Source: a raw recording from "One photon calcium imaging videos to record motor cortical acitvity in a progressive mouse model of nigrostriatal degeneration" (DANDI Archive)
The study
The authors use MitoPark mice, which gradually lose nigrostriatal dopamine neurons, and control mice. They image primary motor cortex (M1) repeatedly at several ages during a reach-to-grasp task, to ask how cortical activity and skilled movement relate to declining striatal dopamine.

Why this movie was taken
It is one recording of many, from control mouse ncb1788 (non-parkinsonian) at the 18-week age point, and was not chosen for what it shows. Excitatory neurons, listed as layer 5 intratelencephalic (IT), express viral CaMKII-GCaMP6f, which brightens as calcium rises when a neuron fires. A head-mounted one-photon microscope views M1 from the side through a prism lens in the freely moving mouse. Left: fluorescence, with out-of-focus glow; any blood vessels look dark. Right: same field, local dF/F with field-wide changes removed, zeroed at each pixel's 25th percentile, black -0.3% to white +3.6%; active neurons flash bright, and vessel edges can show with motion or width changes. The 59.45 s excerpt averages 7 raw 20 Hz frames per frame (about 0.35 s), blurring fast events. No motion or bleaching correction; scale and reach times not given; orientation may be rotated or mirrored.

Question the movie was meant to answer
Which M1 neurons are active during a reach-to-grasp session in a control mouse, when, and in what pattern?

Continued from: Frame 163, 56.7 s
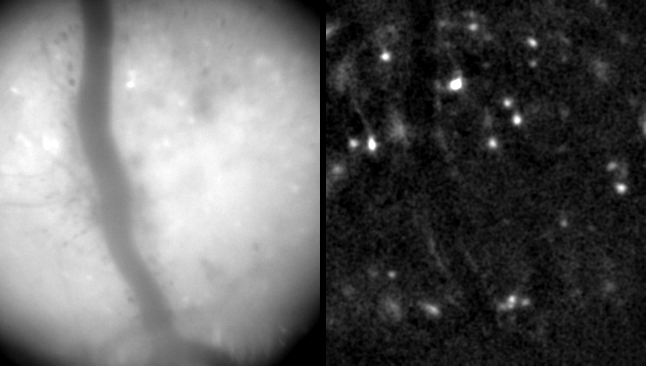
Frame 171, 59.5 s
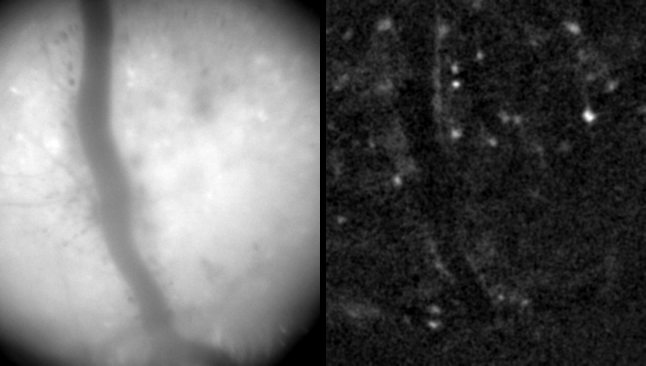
Motor cortex neurons let the broad episode subside over about 1–2 s, leaving a sparser, changing set as the excerpt ends. The strip neuron loses its slender process by 57.7 s, while its soma and active neighbour dim more gradually; dendritic calcium probably clears sooner, as in the earlier cell with an apical process. The low-end cells and far wide-side pair also fade. The intense cell beside the vessel dims steadily but still glows at 59.5 s, probably through dwindling spiking and clearance of a large calcium load. A neighbour just above it appears by 58.1 s and stays weakly active, with its own time course. The recurring dispersed set brightens weakly around 58.1–58.4 s, about a second after a small shift toward the strip.

By 59.1 s, the far wide-side neuron that was intense at 36–38 s brightens, then flares at 59.5 s, probably a fresh burst.

The vessel's borders stay faintly bright on both sides while the tissue moves little, and its lower part measures about 1–3% narrower than at mid-excerpt. Slight constriction or a focus change is therefore possible alongside motion. Without reach times, none of this turnover can be assigned to reaching.

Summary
M1 excitatory neurons fire in small, changing groups; spiking lets in calcium, which brightens GCaMP6f. About a dozen cells were active at 0.0 s, and most had quieted by 3.5 s. Activity then passed between cells with staggered onsets: larger groups appeared near 4.5–6.3 and 10.1–11.2 s, and the field was quietest at about 18–22 s and again near 31.5 s. Broader episodes followed at about 35–37, 45.5–48 and 52–57 s, the last subsiding to a sparser set by 59.5 s. Transients typically fell to half in about 0.9 s, so neurons held bright for 2 s or more were probably spiking repeatedly. Neighbours often rose and fell separately, but one dispersed group returned several times.

The brain repeatedly shifted in the view, clearly at 13.6, 23.1, 32.6 and 43.0 s, as paired bright and dark vessel borders show. Most shifts toward the strip reversed within about a second, fitting displacement, probably from body movement, rather than dilation; a slight lean toward the wide side lasted from about 35 to 40 s. Several active cells kept their signals through shifts, supporting real firing. The raw glow of the whole field also varied by a few percent; dF/F removes this, and neuropil activity, blood volume and focus cannot be separated here.

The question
The movie answers this partly. It shows which visible neurons were active and roughly when: scattered cells on both sides of the vessel, in sparse, overlapping turns. Compare the set at 0.0 s with the tight group at 21.7 s, the dispersed cells at 33.6 s, the persistent pair at 43.0 s and the final set at 59.5 s. Sparse turnover with small shifts also appears in this mouse at 16 weeks and in another control.

It cannot say which firing belongs to reaching, because reach times are missing. Firing order finer than about 0.35 s is lost, and weak signals during shifts are unreliable. Layer 5 IT identity rests on the listing; the CaMKII promoter does not select it and can also label some interneurons (PMC10088982). One control excerpt says nothing about dopamine loss.

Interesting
1. A dispersed group (a strip cell near the vessel, the strip's outer edge and two wide-side spots) brightened at about 18.2, 24.5, 33.6, 44.4 and 58.1 s, with partial returns near 2.8, 15.0 and 29.7 s. In frames with little displacement its members' signals correlated at 0.4–0.65. It often rose 0.7–1.4 s after shifts toward the strip, more than in any of 155 time-shifted comparisons, but not after those at 41.6, 52.8 and 54.9 s. It may follow a movement. Confidence is moderate that it recurs and low for the cause, since it was picked by eye and focus may change. Test: motion-correct, extract cells and align to video and accelerometer data.

2. Apical-like processes dimmed before their somata at about 42.3–43.7 and 56.7–57.7 s. Dendritic calcium may clear faster, as in other layer 5 neurons (PMC6974354), or dendritic spikes may stop first. Confidence is moderate for the timing but low for the cause; a thin process may simply fall below detection first. Test: fast two-photon imaging of soma and dendrite.

3. Low-end neurons on both sides of the vessel were active together near 32.2, 36.4, 51.8 and 56.7 s, but largely through different cells, and over the whole excerpt the two sides were no more correlated than time-shifted data. A fixed row sharing input is therefore not supported; occasional joint recruitment at one depth remains possible. Confidence is low. Test: longer recordings with depth mapped by histology.

